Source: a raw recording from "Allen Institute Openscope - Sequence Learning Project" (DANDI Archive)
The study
Head-fixed mice on a running wheel passively watched three 2 s greyscale natural movie clips (A, B, C) while several visual cortical areas were imaged by two-photon microscopy. Random-order sessions came before and after training sessions in fixed A-B-C order. The study asks whether neurons come to predict a learned sequence, and whether this is common to several areas.

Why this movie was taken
It is one excerpt of many recordings, not chosen for its content. Awake male mouse 684475 (107 days; Cux2-CreERT2;Camk2a-tTA;Ai93) is 7 min into a training session (repeats 67-77 of 500; two earlier training sessions on record). GCaMP6f in upper-layer excitatory neurons brightens when a cell fires. One plane of posteromedial visual cortex (PM), 270 µm deep. Left: fluorescence. Right: same field as dF/F against each pixel's median in this clip, 0% black to +38% white; flickering speckle is noise. Pixel 1.18 µm; 142 frames over 59.26 s, about 0.42 s apart, each averaging 4 raw frames, so brief events are blurred. Clips run back to back without grey: B is on at 0 s, C starts at 0.8 s, A at 2.8 s, B at 4.8 s, and so on, each clip recurring about every 6 s. Recorded running speed is 0 throughout. Motion-corrected, cropped, shrunk and smoothed.

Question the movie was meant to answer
Which cells, if any, change in brightness, when, and is there any consistent relation to the clips?

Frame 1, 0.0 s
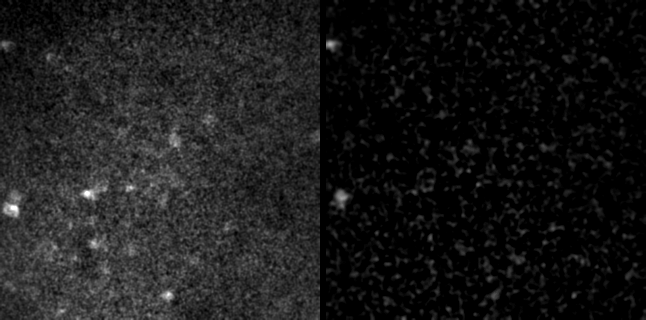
Excitatory neurons of the upper layers in PM, a higher visual area that receives much of its input from primary visual cortex, are being sampled in one thin plane. When one fires, calcium enters through voltage-gated channels and binds GCaMP6f, which brightens within tens to hundreds of milliseconds and fades over roughly a second after a burst. Each frame therefore reports recent spiking, and weak or single spikes may go unseen. The repeating A-B-C order lets the experiment ask whether cells are tied to a particular clip or, through learning, to its expected arrival. With the order fixed, this excerpt alone cannot separate those two.

At this moment, late in clip B, the population is mostly quiet. Only two sites stand clearly above their own median: a cell at the field's edge, and the dimmer member of a close pair of bright cells. Both were probably firing just before or as the excerpt began, so their onset cannot be assigned to B. The pair's brighter member, like most other bright somata, shows little or no dF/F rise; its steady brightness may reflect more indicator or higher resting calcium. The faint ring in the close-up is no stronger than the speckle, so I would not call it an active cell.

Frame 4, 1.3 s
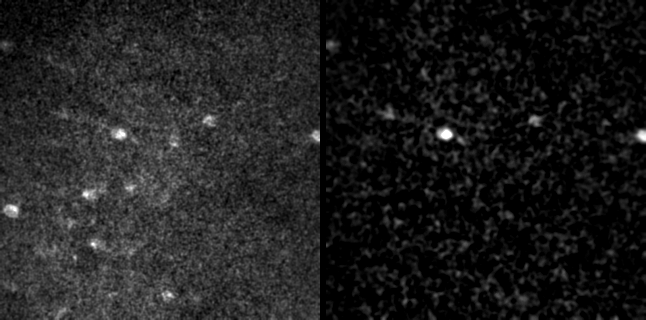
A small group of PM neurons starts firing around the switch from B to C. One cell near the middle of the field, at its own median at 0.4 s, is faintly up at 0.8 s and saturates the dF/F scale by 1.3 s. A cell at the opposite edge from the earlier active pair follows the same course. This steep climb over two frames suggests a burst of several spikes. A third soma and a fainter patch also rise by 1.3 s, and the general speckle thickens, perhaps because axons and dendrites in the neuropil share a visual drive.

The dimmer member of the pair returned to baseline by 0.4 s and the field-edge cell has dimmed, as expected for calcium being cleared after earlier firing.

The new onsets could reflect the first images of C, the end of B or learned anticipation. The frame averaging blurs their order, and chance firing cannot be ruled out in one pass. The next C onset, near 6.8 s, is the first test.

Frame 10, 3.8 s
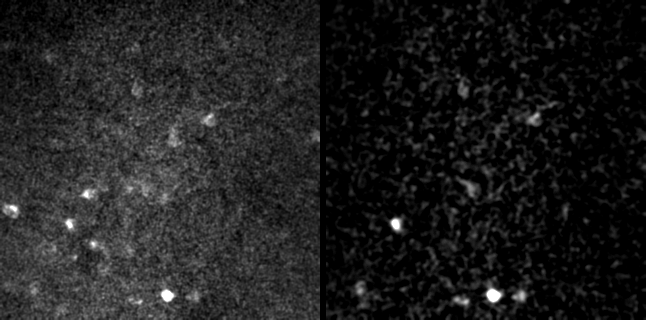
Activity in PM passes from one small set of neurons to another as clip C gives way to A. The mid-field cell stays saturated through 1.7 s, then fades to near baseline by 2.9 s, as expected once its burst stops and calcium is cleared. The edge cell is already down at 2.1 s. The fainter patch from 1.3 s proves to be a cell, which peaks at 2.5 s, late in C.

A cell in the lower field climbs gradually from 1.7 s to a bright plateau at 2.9-3.4 s, probably repeated spiking that spans the switch to A. Its close neighbour rises mainly between 3.4 and 3.8 s, about 1 s into A. Another soma climbs over 3.4-3.8 s, and several weaker sites appear at 3.8 s.

Such staggered onsets would fit cells driven by different moments within each clip, though chance firing could look the same. The third soma brightens again in A, so it is not exclusive to C onset.

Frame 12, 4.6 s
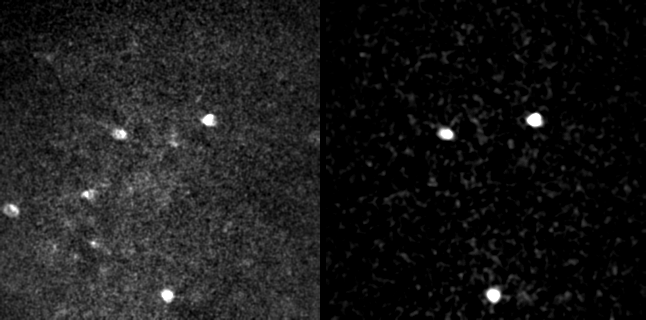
In the second half of clip A, two PM neurons that had fired around C onset burst again. The third soma of 1.3 s, which lies right of the midline and was only moderately raised at 3.8 s, saturates the dF/F scale at 4.2 s and stays there, so it probably fires a strong or repeated burst about 1.4 s into A. The mid-field cell that led at C onset is near its median at 4.2 s and saturated by 4.6 s, just before B. Neither cell is therefore tied to C onset. Late images of A or anticipation of B could both explain this firing; the same phase returns near 10.6 s.

In the lower field, the cell that held the plateau across the switch from C to A fades, while its neighbour dips at 4.2 s and brightens again at 4.6 s, which suggests renewed spiking rather than one slow decay. The left-hand cell bright at 3.8 s falls to about a third of its signal in one frame, as after a brief burst. A steady neighbour argues against the plane having shifted away from it. The weaker sites of 3.8 s also mostly fade, so that broader rise was short-lived.

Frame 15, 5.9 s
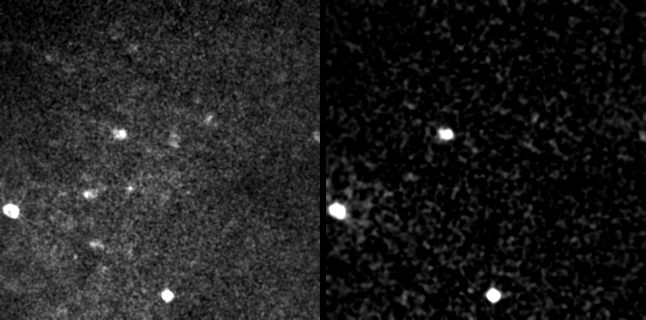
A different PM neuron joins in mid-B, while two cells active in late A keep firing. The left-edge cell stays near its median until 5.5 s, then saturates the dF/F scale by 5.9 s, about 1.1 s into B. This looks like an abrupt burst triggered well after the clip switch. The faint haze around it may be active processes or scattered light from the soma. This cell is the brighter member of the close pair, which was quiet at nearly the same phase of B at 0 s, so its burst is new rather than a repeat; the next pass, near 11.9 s, is the next test. The right-edge cell of 1.3 s also rises weakly at 5.9 s.

The cell right of the midline is already fading at 5.0 s and is near baseline by 5.9 s, so its burst probably ended around the switch as calcium was cleared. The mid-field cell stays bright, and the strong lower-field cell swells at 5.0 s, then shrinks. Such long signals suggest continued spiking. The lower-field cell began in A, after its neighbour, and is still bright in mid-B, so it is not confined to A.

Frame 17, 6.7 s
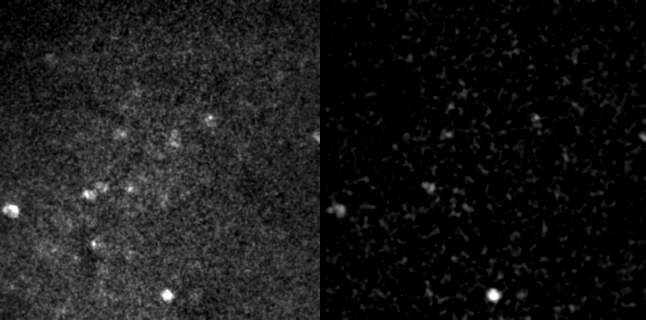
Two of the three strongly active neurons fall silent as clip B ends, and no new strong burst replaces them. The left-edge cell drops from saturation to a moderate signal by 6.3 s and to about a third of its peak by 6.7 s, so its mid-B firing was probably one brief burst. The mid-field cell shrinks, then nears baseline, so its firing from late A has stopped too. The lower-field cell is only slightly smaller; GCaMP6f decay alone could not hold it up this long, so it is probably still spiking.

The dimmer member of another close pair, in the left interior of the field, rises weakly at 6.7 s; it was not active at 0 s. The right-edge cell stays faintly up at 6.7 s, but its rise dates from mid-B, so it is not an early response to C. C is only just due, and the C-onset test remains open.

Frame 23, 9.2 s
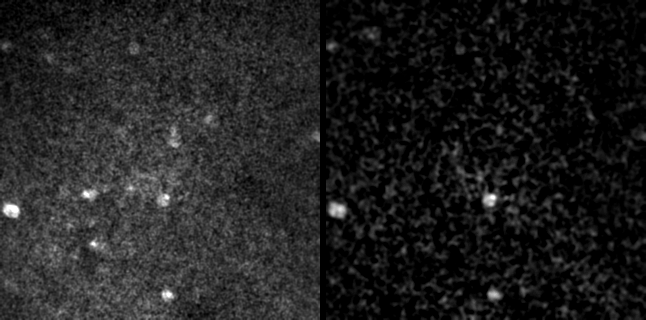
PM goes quiet through most of clip C, then a new group of neurons fires around the switch to A. The C-onset test gives no support for a reliable response: at 7.1-7.6 s, the phase that drove strong bursts near 1.3 s, no cell begins a clear rise, so those bursts were chance or vary between repeats. The interior pair's weak signal fades as well.

The mid-field cell brightens only at 8.4 s, late in C, after firing at C onset and from late A into B before, so its timing wanders. The cell that peaked late in C on the first pass stays quiet.

The lower-field cell falls steeply by 7.6 s, flickers, then jumps at 8.8 s and fades partly by 9.2 s. On the first pass it was its neighbour that spanned the C-to-A switch, and this cell rose 0.6-1.0 s into A, so the match in phase is poor. The left-edge cell rises at 8.8 s and is strong by 9.2 s, so it is not exclusive to mid-B. A soma just below the centre of the field, not clearly active before, bursts about 0.4 s into A. The speckle thickens and several faint somata appear, probably a broader drive that includes neuropil.

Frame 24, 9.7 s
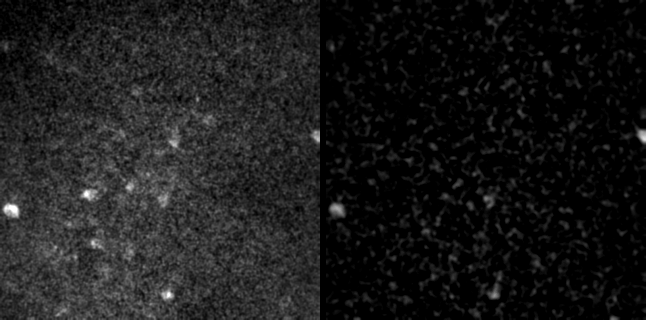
PM's burst group from the C-to-A switch winds down at different rates, and about 0.9 s into A one other neuron takes over. The right-edge cell goes from a faint signal at 9.2 s to saturating the dF/F scale, probably through several spikes within one frame interval. It is the edge cell that burst near 1.3 s and rose weakly in mid-B, so it has now fired in all three clips and is not exclusive to C onset.

The soma below the centre falls to less than a third of its signal in one frame, fast enough for GCaMP6f clearance after a short burst. The lower-field cell also fades, while the left-edge cell keeps about two thirds of its signal, perhaps because it spiked longer. Steady bright somata argue against a plane shift.

The broader faint rise has gone too. In the first pass, weak sites and two clear somata came up at nearly this phase of A (3.8 s), but no comparable group does now, which points to variation between repeats.

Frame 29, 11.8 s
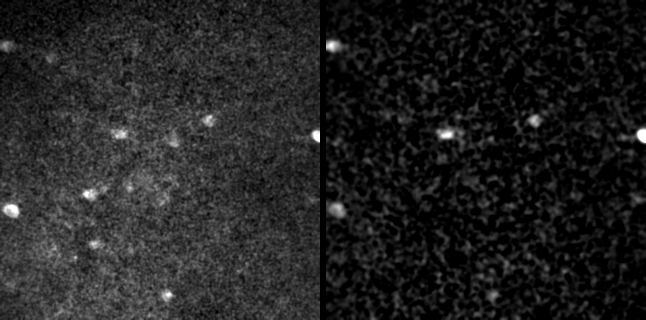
Late clip A leaves PM nearly silent this time, then separate neurons fire around the switch to B and in mid-B. Only the left-edge cell stays weakly raised at 10.1-10.5 s, so the bursts of 4.2-4.6 s did not repeat at the same phase. The right-edge cell is nearly down by 10.1 s, as after a short burst.

The upper left-edge cell, last up 1.2 s into B at 0 s, jumps at 10.9 s and stays strong, probably through continued spiking. With B only about 0.1 s old, late A, B onset or anticipation could each explain its start.

About 1 s into B, the right-edge cell saturates, at the phase of its weak rise in the previous B. The mid-field cell appears abruptly, as it was also bright in mid-B at 5.9 s, and the cell right of the midline strengthens after a faint rise. None is clip-exclusive, but B now brings back several of the same cells. The lower left-edge cell, up since 8.8 s, strengthens only moderately and does not repeat its 5.9 s burst. The speckle also thickens, as it did in the last mid-B, perhaps partly neuropil drive.

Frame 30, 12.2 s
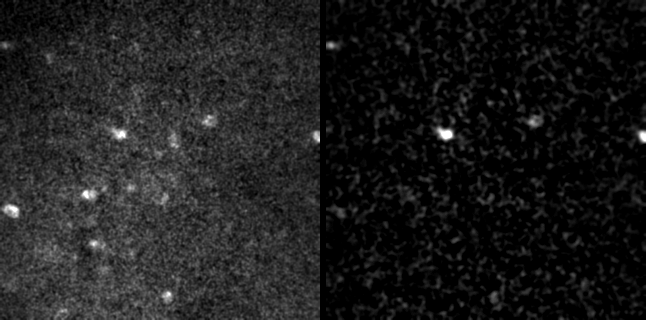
Past the middle of clip B, about 1.4 s in, PM's activity narrows to one dominant neuron as the others from this clip wind down. The mid-field cell grows from a small bright core to a fully saturated soma, so it probably fired further spikes after its abrupt onset, although a burst late in the previous frame with GCaMP6f still brightening could look similar.

The right-edge cell is still bright but smaller, and the upper left-edge cell fades to a weak signal, both consistent with calcium being cleared after firing slowed or stopped. The cell right of the midline dims to a faint ring, as expected for indicator largely kept out of the nucleus. The lower left-edge cell, raised since the switch to A, at last nears baseline. The background speckle thins too, which suggests that any shared neuropil drive was short.

At this phase of the previous B (6.3 s), the mid-field cell was also bright, though fading after a start in late A, and the right-edge cell was weakly up. The left-edge burst is what fails to return, so part of the mid-B group recurs while its strength and membership vary.

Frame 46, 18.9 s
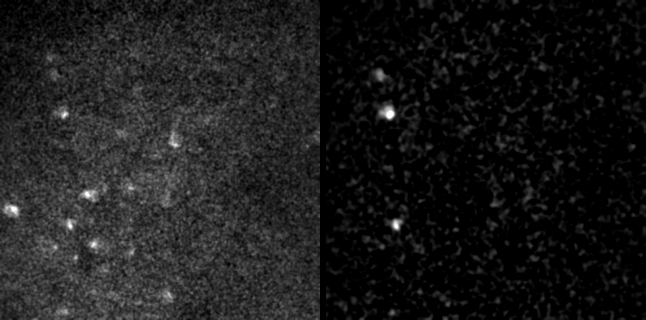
PM keeps passing activity between small sets of neurons, and the late-A pair of the first pass returns. The mid-field cell stays saturated to 13.4 s, about 0.6 s into C, which suggests it kept spiking across the switch, but it is nearly silent by 14.3 s. C onset again recruits no clear new burst. Late in C the dimmer member of the interior pair rises modestly and a lower right-edge cell brightens for about one frame.

At 16.0 s, 1.2 s into A, the mid-field cell and the cell right of the midline saturate together, as they did at 4.6 s; two cells in the lower left of the field are also up over 16.0-16.4 s. The pair was silent at this phase at 10.1-10.5 s, so it repeats on two of three passes. It starts about 0.8 s before B, so images of A explain it as well as anticipation or chance. The mid-field cell is down by 17.7 s, while the cell right of the midline fades more slowly.

The upper-left cell of 2.5 s climbs through the first half of B, dips, and saturates by 18.9 s, joined by the left-hand cell of 3.8 s and a weaker neighbour. With C only 0.1 s old, their firing probably began in B.

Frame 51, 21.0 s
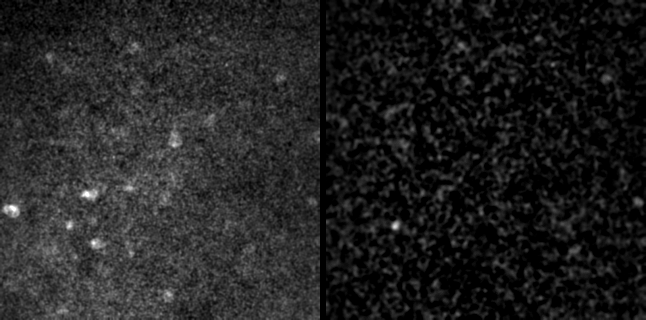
Two PM neurons each fire a second burst during clip C, at different times, while C onset again recruits no clear new cell. The upper-left cell falls from saturation at 18.9 s to a modest signal at 19.3 s, then rebuilds to saturation by 20.2 s, about 1.4 s into C. It also peaked late in C at 2.5 s, so this phase has recurred after two passes without it. The lower-left cell fades until 20.2 s and rebounds to saturation at 20.6 s, just before A. Clearing calcium can only dim GCaMP6f, so each rebound needs new spikes. The staggered timing argues against one shared input or a whole-plane shift.

About 1 s into C, a lower-right cell appears abruptly and fades over the next second, as after a short burst, while the mid-field cell rises modestly through 20.2 s.

With A just begun at 21.0 s, only the lower-left cell remains clear. Two faint right-hand somata and denser speckle may reflect weak drive. The lower-left cell is the one that burst about 1 s into A at 3.8 s, so its late-C firing is a new phase for it.

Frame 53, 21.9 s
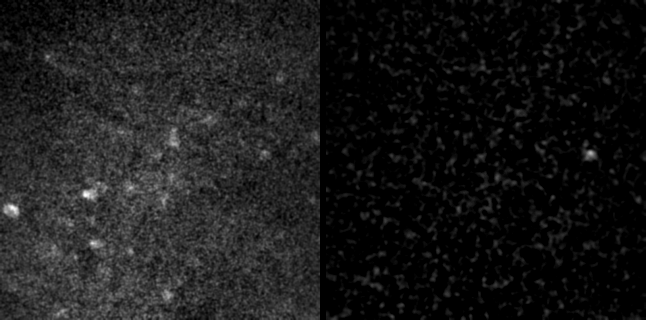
PM's firing passes from the lower-left neuron to one right-hand neuron during the first half of clip A. The lower-left cell dims sharply by 21.4 s and is at baseline by 21.9 s, so its late-C burst has ended. On the first pass the same cell peaked about 1 s into A, the phase at which it is now silent. The close pair and other bright somata hold their brightness, which argues against a shift of the plane.

The right-hand cell lies slightly inside the field edge. It appears at 21.4 s, about 0.6 s into A, and is a little brighter and more compact by 21.9 s, so it probably fired over both frames, though less strongly than the saturating bursts. Other cells were active about 1 s into A at 3.8 and 9.7 s, but this is none of them, so each pass has brought a different neuron at this phase.

The two faint right-hand somata of 21.0 s fade out, the edge one last. The speckle thins too, so any weak shared drive at the switch to A was brief.

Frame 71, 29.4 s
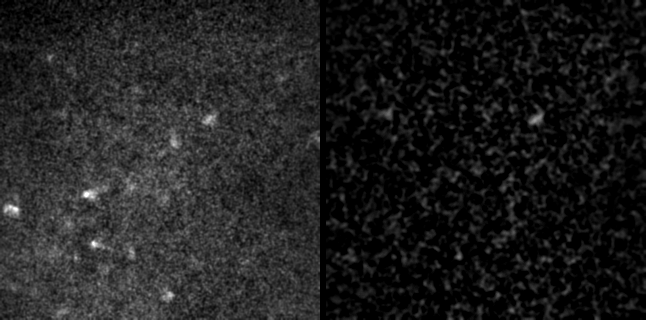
PM keeps handing activity among a few neurons through a full B-C-A pass, without a shared burst at any clip switch. At 23.1 s, early in B, only the bright left-edge soma is weakly raised. At 23.5 s the lower-field cell flashes and the lower right-edge cell of 14.7 s rises; the latter is strongest as B ends at 24.8 s and fades in early C. The higher right-edge cell that fired in mid-B at 11.8 s shows little. An upper-right cell, faint in late B, is stronger 0.8 s into C, joined by the mid-field cell; both are near baseline by 26.5 s.

A different upper cell jumps at 26.5 s, 1.7 s into C, dims to a third by 27.3 s and rebounds by 28.2 s, so it probably fired again after the switch to A. The interior pair's dimmer member bursts about 0.9 s into A, its strongest signal so far, together with a brief rise in a neighbouring upper cell. Its earlier activity was late in B and late in C, so it is not clip-exclusive. The late-A burst of the cell right of the midline does not return.

All are down by 29.4 s, 0.6 s into B, when the cell right of the midline brightens moderately and the upper-left one weakly.

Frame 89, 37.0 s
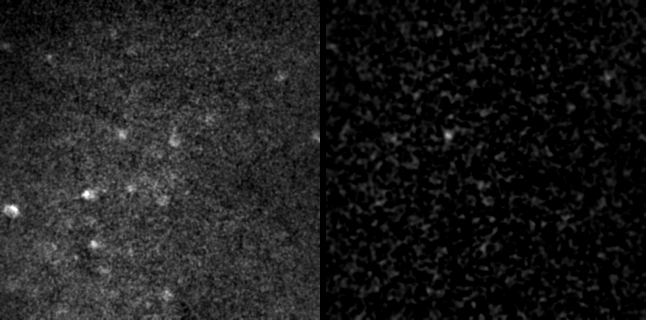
PM neurons keep firing in small, changing groups, and several cells return close to earlier phases. An upper-right cell peaks at 29.8 s, 1 s into B. After a quiet end of B, one upper cell saturates 1.1 s into C and is down by early A, consistent with a short burst. The upper-left cell fires as C ends at 32.8 s, its third late-C event. The lower-field cell rises at 33.2 s and saturates at 33.6 s, 0.8 s into A, near its first-pass phase, joined by the upper-right cell and, from 34.0 s, by the cell right of the midline in its third late-A burst. Late A was almost silent at 10.5 s, so any such response is unreliable.

The upper left-edge cell then rises just after the switch to B at 34.9 s and saturates by 35.3 s, and the right-edge cell joins it by 35.7 s, 0.9 s into B. The same two cells were bright together at 11.8 s, and the left one began within about 0.1 s of B both times. Neither fired clearly in the three B clips between. A response that varies between repeats, or chance, remains possible. At 37.0 s, C has just begun, and the mid-field cell is modestly raised.

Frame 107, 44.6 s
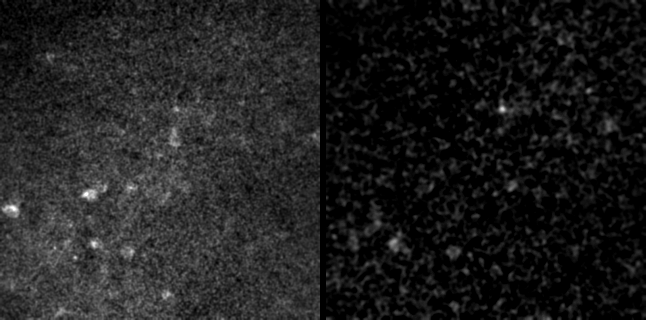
One PM neuron now fires repeatedly across all three clips, ending in this interval's strongest burst. The mid-field cell, modestly raised as C begins, is down by 38.2 s, bright 0.7 s into A, nearly down again by 40.8 s and saturated 1.2 s into B. Each rebound needs new spikes. Faint streaks flanking its soma at 42.0 s are probably calcium-filled dendrites. It is silent by 43.3 s, consistent with a short burst and GCaMP6f clearance. It was also strong in mid-B at 5.9 and 12.2 s, but its A response means it is not B-exclusive.

The right-hand cell of 21.9 s peaks as C ends and fades through A; a larger neighbour joins it in A and is up again in mid-B. The cell right of the midline saturates at 40.3 s, 1.5 s into A, its fourth burst near this phase. At 41.6 s, 0.8 s into B, the right-edge cell brightens and the upper left-edge cell rises weakly, the third time these two have been up together in mid-B. C onset again recruits only a weak site; by 44.6 s, just before A, a small upper spot and lower-left cells are modestly raised.

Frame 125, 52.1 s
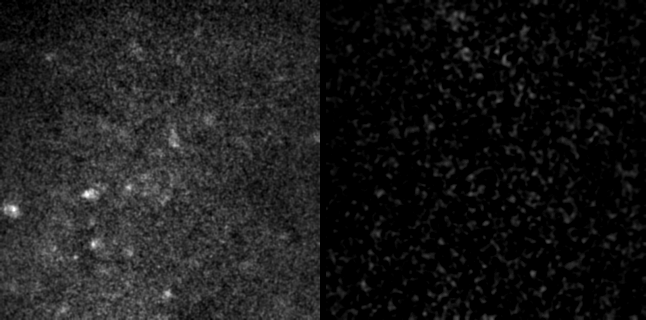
Strong firing stops in PM for a full A-B-C cycle, with only weak, scattered rises and no burst that saturates the dF/F scale. The small upper spot and lower-left cells raised just before A have faded by 45.8 s, when a right-hand cell, lower than those of the previous A, rises modestly about 1 s into A. A cell at the lower left that fired 1.5 s into the previous A is weakly up at nearly the same phase at 46.2 s. One lower-left cell is weakly up again as B begins, along with two fainter lower sites.

Mid-B fails to repeat: neither edge cell nor the mid-field cell rises at any point in this B. C again recruits no clear cell at 49.6 s. At the next C-to-A switch (50.9 s), an upper-left cell and a right-hand cell rise modestly instead of the 44.6 s group, and by 52.1 s only faint upper patches remain.

The diffuse signal still dips late in A and rises about 0.7 s into B, as on earlier passes. If it comes from neuropil, visual input kept arriving while the somata were quiet, and the lull reflects the cells' excitability, internal state or chance.

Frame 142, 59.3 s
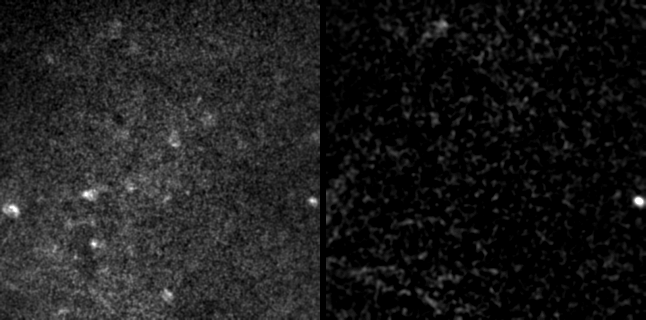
PM leaves its quiet spell and again passes firing between a few separate neurons. Late in B (54.6 s) a lower-left cell saturates the dF/F scale, then is mostly down by 55.5 s, consistent with a short burst. It is the left-hand cell of 3.8 and 20.6 s, so it has now been strong in all three clips. The lower-field cell peaks at 55.1 s, 0.3 s into C, and stays moderately raised into early A, about 2 s too long for one brief burst, so it probably kept spiking. Its earlier bursts were mostly in A, so it is not clip-exclusive. An upper cell and then a lower-left cell flash 0.4-0.8 s into A.

The lower right-edge cell rises as B starts at 58.8 s and is strong 0.5 s in; it is the cell of 24.8 s, not the mid-B edge cell higher up. Streaks across the lower field could be active processes or slight tissue movement, though the steady bright somata argue against a large shift.

Across the excerpt, somatic firing is sparse and no cell responds on every pass, though some favour a phase, such as late A or mid-B. The diffuse signal is steadier: on all nine passes compared it is brighter in mid-B than in late A.

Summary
Upper-layer excitatory neurons in PM take in calcium when they spike, and GCaMP6f turns this into transients that outlast the firing. In this minute their firing was sparse and passed between a few cells. A mid-field and a right-edge cell burst at 1.3 s. The mid-field cell and one right of the midline were saturated together at 4.6 and 16.0 s, both late in A. A left-edge burst came at 5.9 s, and a mid-B group at 11.8-12.2 s. Other cells followed at 18.9-20.6, 23.5-28.2, 31.9-36.6 and 38.7-42.4 s. Strong somatic bursts were absent from about 43 to 54 s, then single cells burst at 54.6, 55.1, 57.6 and 59.3 s.

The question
The movie answers partly. Individual cells clearly brighten, and none responds on every pass, but firing is not wholly unrelated to the clips. The cell right of the midline was strong 1.2-1.7 s into A on four of ten passes. The right-edge cell was up 0.8-1.3 s into B on four of nine (once weakly). The mid-field cell was raised between mid-B and early C on seven of ten, but also fired in A. More cells repeated at the 6 s sequence period than at six other periods tried. I picked these phases afterwards, so single-cell claims are weak.

The most consistent relation is diffuse. Brightness between the somata peaks in mid-B and is lowest late in A, by about 1%, and the mid-B excess appears on all nine passes compared. It is probably neuropil, which in V1 responds more reliably than nearby somata (PMC5519560), but stray monitor light is not excluded. In a random-order session of this mouse a day later, the diffuse signal again rose in mid-B and the same right-edge cell fired 0.8-1.3 s into several B clips. This favours clip-driven responses over sequence prediction for these two signals. In the fixed order here, visual drive and prediction remain inseparable for the others.

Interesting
1. Strong somatic bursts ceased for more than one A-B-C cycle (about 43-54 s) although the clips and recorded running did not change, and the diffuse signal still rose in B. This could be a dip in arousal, or chance. In stationary mice, spontaneous arousal cycles lasting seconds change how well visual areas encode images (PMC12021030). I am sure of the lull, unsure of its cause. Pupil size and population activity across all 500 repeats would test it.

2. Some signals outlast a short burst. The lower-field cell stayed raised from about 3.4 to 7.1 s, with a dip and rebound, from A through B into early C, and again for over 2 s from 55.1 s. Repeated spiking is likely; whether recurrent input or successive images sustain it is a guess. Spike inference at the full frame rate, or targeted electrical recording, could tell, and random clip order or grey gaps would show whether it depends on the images.

3. Two cells at opposite field edges were bright together in mid-B at 11.8 and 35.7 s, and more weakly at 41.6 s. They may share input or tuning despite their distance. Residual field movement was under half a micrometre, so motion is an unlikely cause, but three coincidences are few and my confidence is low. Trial-by-trial correlations across the session, against shuffled repeats, would test it.

